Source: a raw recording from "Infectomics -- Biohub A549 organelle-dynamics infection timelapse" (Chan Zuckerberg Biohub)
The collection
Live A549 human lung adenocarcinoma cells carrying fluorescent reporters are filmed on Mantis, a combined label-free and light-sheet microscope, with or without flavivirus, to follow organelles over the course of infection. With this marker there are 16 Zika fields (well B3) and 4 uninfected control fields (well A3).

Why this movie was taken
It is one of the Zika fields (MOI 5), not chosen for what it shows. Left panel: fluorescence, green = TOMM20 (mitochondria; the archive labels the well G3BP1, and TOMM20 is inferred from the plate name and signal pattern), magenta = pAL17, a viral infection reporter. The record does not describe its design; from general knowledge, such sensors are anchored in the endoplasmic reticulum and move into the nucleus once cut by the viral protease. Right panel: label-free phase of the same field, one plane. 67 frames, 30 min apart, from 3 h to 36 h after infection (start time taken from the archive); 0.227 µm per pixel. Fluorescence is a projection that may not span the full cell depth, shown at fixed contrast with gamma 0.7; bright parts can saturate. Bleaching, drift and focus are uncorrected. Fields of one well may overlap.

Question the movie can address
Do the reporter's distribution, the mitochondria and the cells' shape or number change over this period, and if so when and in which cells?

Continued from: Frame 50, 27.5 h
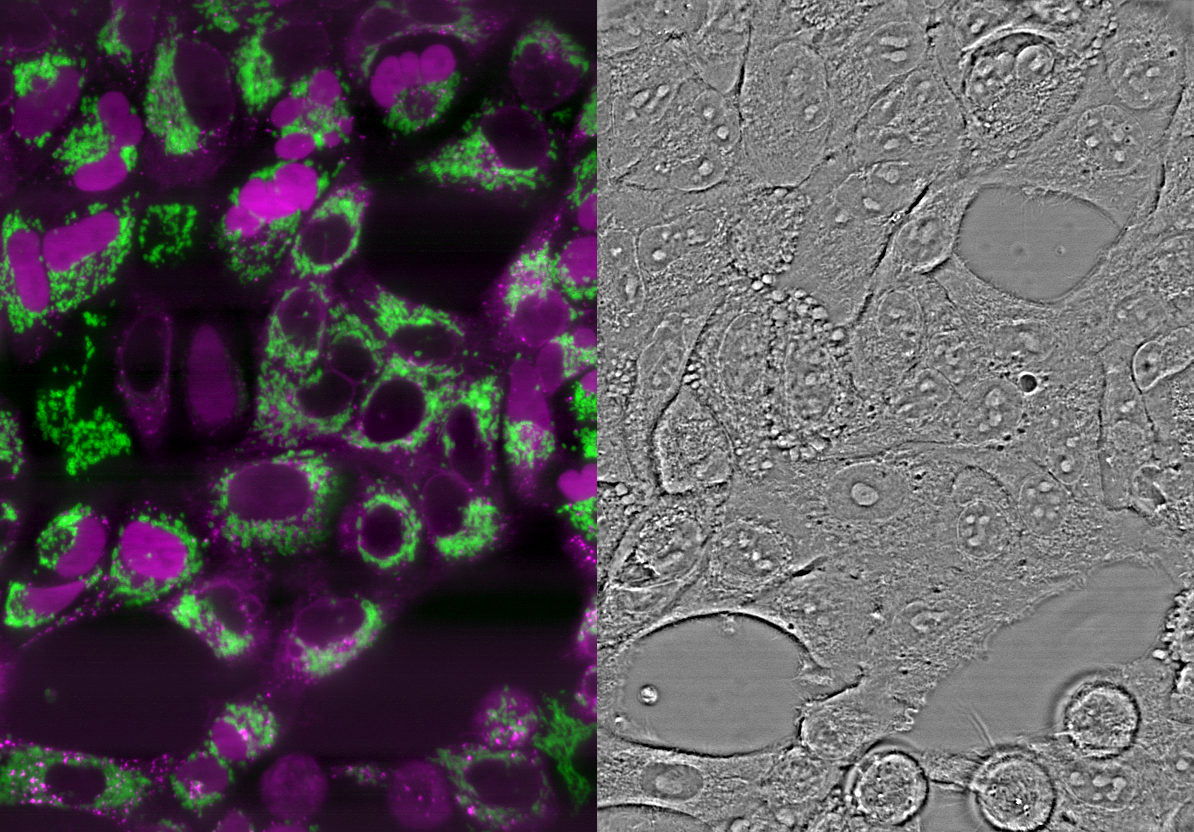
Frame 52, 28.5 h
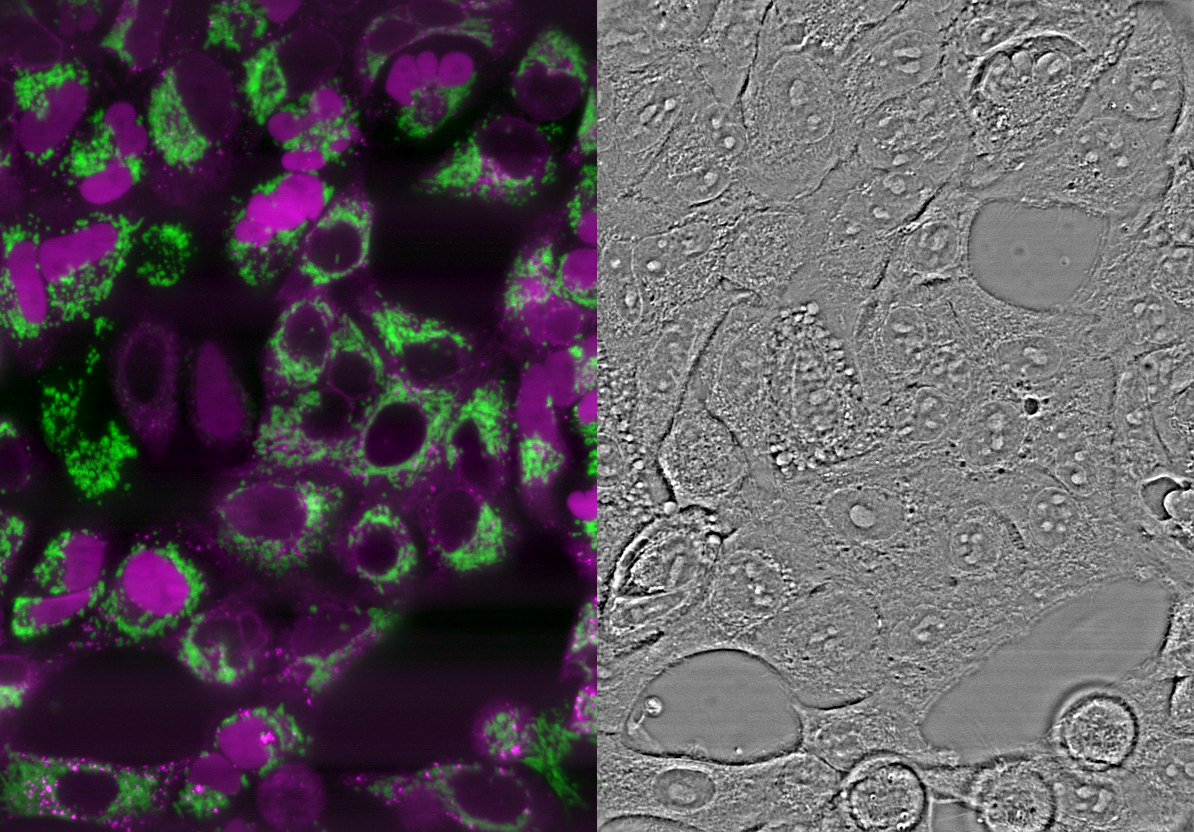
Two daughters at the bottom edge now have pAL17-rich nuclei, as their mother did before she rounded, so a protease-positive cell divided and its daughters re-imported the reporter. As they flatten after division, the upper daughter's reporter concentrates in one rounded nucleus beside its mitochondria, brighter than the lower daughter's. Earlier daughters re-excluded pAL17, so mitotic mixing is a weaker explanation, though these nuclei must stay filled as the cells spread.

The lowest island cell's daughters flatten further and keep dim nuclei. In the left one, pAL17 outlines small compartments beside the nucleus, probably nuclear lobes or micronuclei bounded by ER-continuous envelope. This supports faulty mitosis as one source of lobed nuclei here.

In the vesicle-filled, TOMM20-poor cell, weak pAL17 now fills the nucleus at nearly twice its 23 h level, whereas its partner's nucleus stays dark, so protease activity is plausible. Lower left, the paired protease-positive cells become sharply refractile and folded from 28 h, suggesting contraction or early cytopathic change. The large-nucleus cell's haze has not risen, and the three bottom-edge cells remain round.

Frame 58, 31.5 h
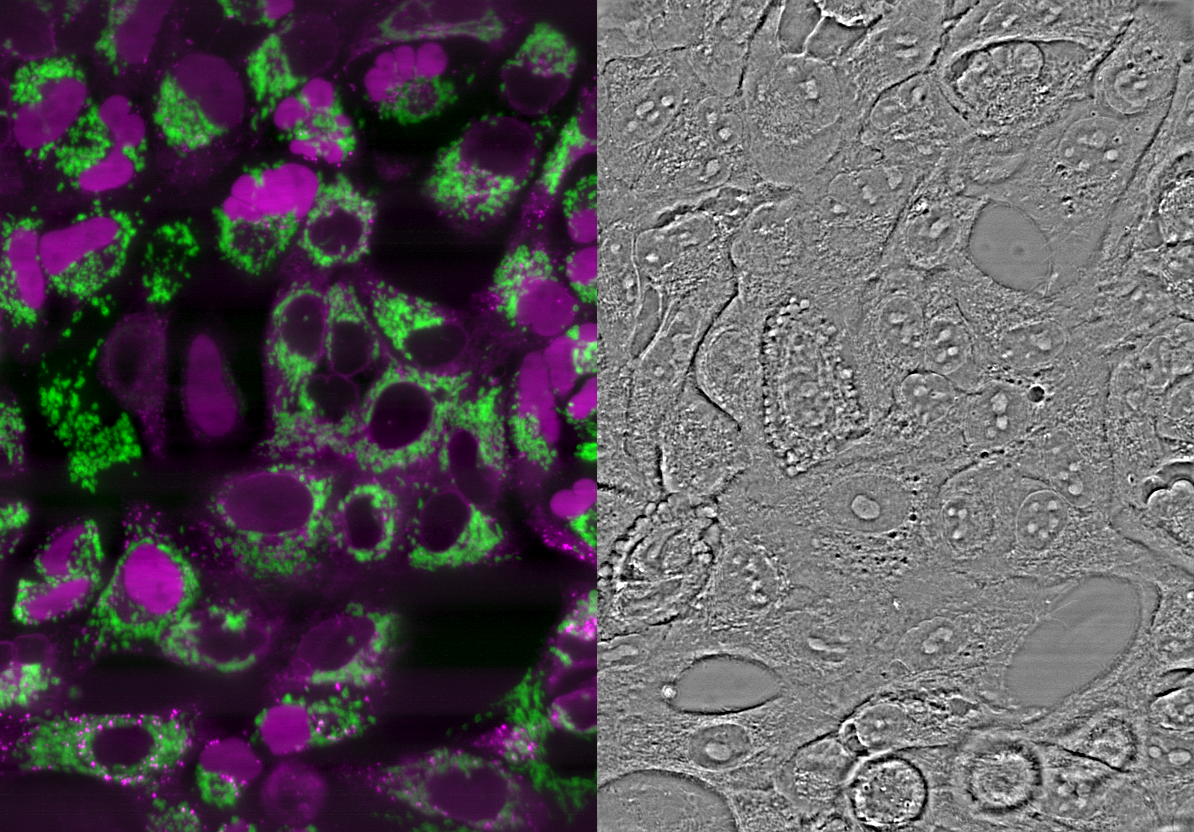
The likely protease-positive bottom-edge daughters pass the test set earlier. The upper one extends cytoplasm and mitochondria away from its nucleus, yet pAL17 stays in both nuclei through 31.5 h. Incomplete sorting after mitosis is now less likely, and NS2B-NS3 cleavage remains the better explanation.

Responders are still being added. In the upper-left group, one cell that was dim at 21 h now has a clearly filled nucleus, and a large neighbour more than doubles its nuclear signal between 27.5 and 31.5 h, so protease activity reaches cells many hours apart.

The epithelium is still motile despite infection. Cells bordering the three large gaps advance and shrink them, and the puncta-rich cell at the lower left moves into one while another gap opens behind it, so this is partly a shift of cells rather than net growth.

Damage appears gradual and varied. The paired protease-positive cells at the lower left become more granular and vesicle-bordered, but keep filled nuclei and mitochondria, so they have not visibly lysed. In the TOMM20-poor cell, vesicles line the margin and pAL17 stays nuclear, strengthening the infection reading. None of the three round bottom-edge cells visibly cleaves; the rightmost becomes smaller and less sharply rounded, its fate unresolved.

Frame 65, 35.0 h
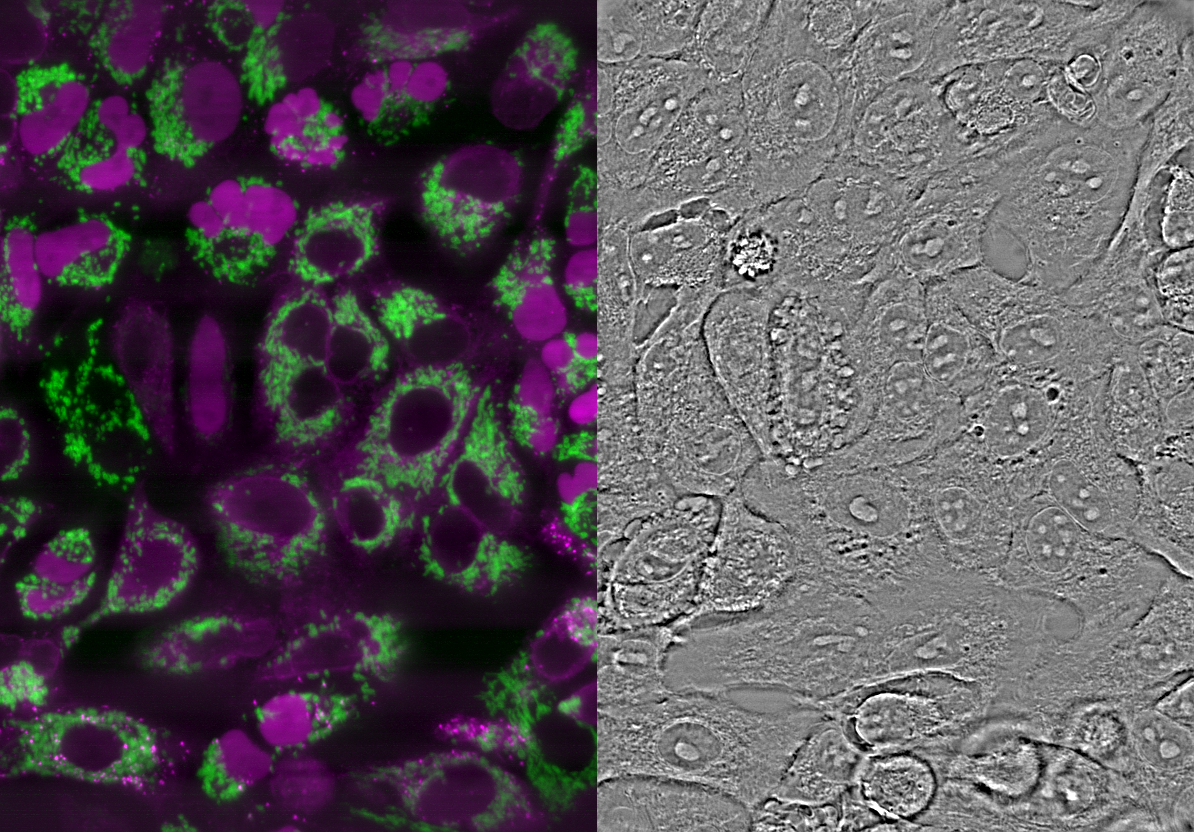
A protease-positive cell is now probably entering mitosis. The brightest lower-left cell keeps its nucleus filled through 34.5 h, then loses most nuclear pAL17 by 35 h, while a weaker, even signal spreads through the cell and its mitochondria ring the former nucleus. Because its neighbours remain bright, bleaching cannot explain this. In phase the nucleoli vanish at the same moment and the margins retract, which fits nuclear envelope breakdown mixing the reporter into the cytoplasm. Membrane rupture is less likely while diffuse reporter remains inside the cell, though it cannot be excluded from this one step.

A reporter-negative cell beside the upper-left group follows another course: by 33 h it contracts into a blebbed, granular ball as its TOMM20 fades, suggesting apoptosis-like death of unknown cause, though rounding out of the imaged depth could add to the fading. This cell is a daughter of the slow reporter-negative mitosis at 12.5 h, and its mitochondria had stayed in short pieces since then, so it may have left that division damaged. The nearby clumped cell instead spreads its mitochondria around its nucleus, so that stress was at least partly reversible.

Surviving cells keep closing the gaps, and both bottom-edge daughters retain nuclear pAL17.

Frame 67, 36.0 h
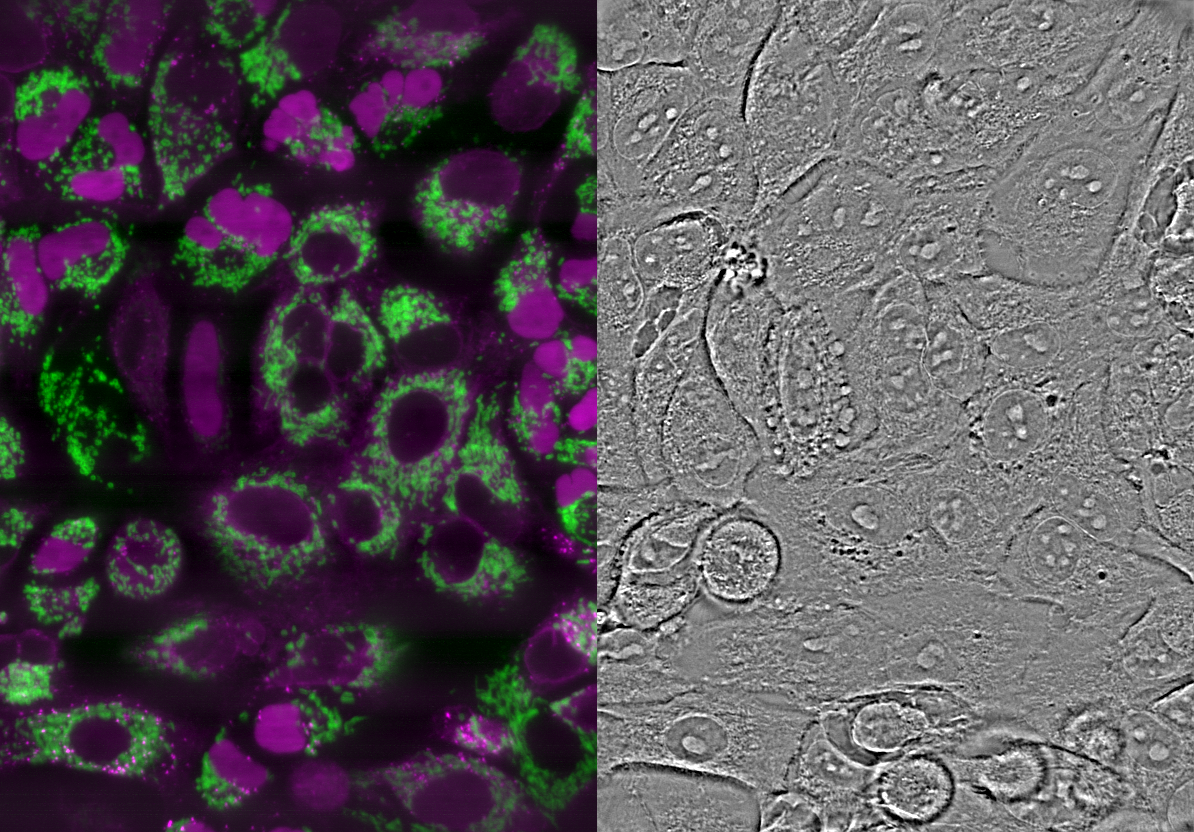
The emptied lower-left cell is probably in mitosis. Within an hour of losing nuclear pAL17 it rounds up smoothly and scatters TOMM20-bearing fragments through the cell, while keeping cytoplasmic pAL17; a permeabilised cell should lose soluble reporter and would be unlikely to round so neatly. It has not divided. A moderately reporter-filled cell in the upper left repeats the sequence: its nucleoli and nuclear signal fade, mitochondria spread as short pieces across its centre and its margin retracts. The lower of the paired lower-left cells also loses its filled nucleus in the last half hour, with TOMM20 left as scattered fragments; mitotic entry is the likely reading, but one frame cannot exclude damage.

The reporter-negative ball breaks into granular remnants as TOMM20 almost vanishes, strengthening the death reading.

By 36 h, infection has most likely produced asynchronous protease activity, with pAL17-filled, often lobed nuclei beside dim ones. Most positive cells retain mitochondria and remain attached. In two uninfected fields nuclear pAL17 fades over the same period instead of rising, which ties the filling to infection. Those fields also contain lobed nuclei, vesicle-laden cells and granular dying cells, so none of these can be firmly attributed to Zika.

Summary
Zika's polyprotein is cut at the ER partly by NS2B-NS3. If pAL17 works like similar sensors, this protease frees the reporter to enter the nucleus. At 3 h the A549 cells are spread, with mostly threadlike mitochondria and pAL17 mainly in cytoplasmic haze and puncta. Nuclear pAL17 rises in some cells from about 12.5-15.5 h, is strong in several by 19 h, and spreads to further cells at the right margin and upper left between about 25 and 32 h. It mostly persists to 36 h, while central-island nuclei stay dim, so infection, protease level or reporter response differs between neighbours.

The population keeps dividing and moving. Divisions occur from about 8.5 h to 26.5 h, and cell-free space falls from about a third of the field to almost none by 36 h. Mitochondria fragment and surround the chromosomes in mitosis, then gather beside daughter nuclei. Established positive cells keep their TOMM20 and mostly stay attached, although some become granular. One reporter-negative cell, a daughter of a slow mitosis at 12.5 h, blebs by 33 h and breaks up by 36 h. Three pAL17-positive cells lose nuclear signal in the last 1-1.5 h, most likely on entering mitosis, and none has divided by the end.

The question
The movie answers this partly. Reporter redistribution is clear: compare the dim nuclei at 3 h with the filled nuclei of the upper-left, above-island and lower-left cells at 25.5 and 28.5 h, most still filled at 36 h. The 15.5 h onset rests on the lower-left and upper-left cells, not on the lowest island cell, whose nuclear signal was high at 3 h and then fell. Two uninfected fields show no such filling; their nuclear pAL17 fades with time, and another field of the Zika well fills similarly. Mitochondria reorganise locally, but no common collapse follows reporter entry. Shape changes include rounding and vesicles; lobed nuclei were present from the start. Divisions add cells and at least one probably dies, but movement across the field edges prevents a reliable net count. Lobed nuclei, vesicle-laden cells and dying cells also occur without virus, so linking these to Zika needs counts across fields and an independent infection marker.

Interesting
1. Protease activity may permit mitosis. A bottom-edge cell with a pAL17-filled nucleus rounds at 25.5 h and divides about an hour later, and both daughters hold nuclear pAL17 from 28.5 to 36 h. A strongly positive lower-left cell rounds at 36 h. I am fairly confident of the division, less so that the reporter measures protease alone. Two other bottom-edge cells stay round for more than 15 h, so some mitoses may stall. Chromatin and viral-protein labels with longer tracking would test this.

2. Many of the brightest pAL17 nuclei are lobed, but the lobes come first. In two upper cells they are outlined at 3-9 h, before the reporter enters, and uninfected fields contain lobed nuclei too. Faulty mitosis in this cell line is a likely source; the small compartments in one dim-nucleus daughter at 28.5 h fit that. Whether lobed cells respond more readily is open. Lamin imaging with lineage tracking in infected and control wells could test it.

3. A TOMM20-poor cell carries clear vesicles by 15.5 h, before its nucleus gains pAL17 about fivefold between roughly 15 and 30 h; the vesicles later line its margin, without visible lysis. Viral vacuolation, lipid storage or stress could explain them; my confidence in a viral cause is low, since vesicle-laden cells also occur in uninfected fields. ER, lysosome and lipid dyes, plus a protease inhibitor, would help distinguish these.

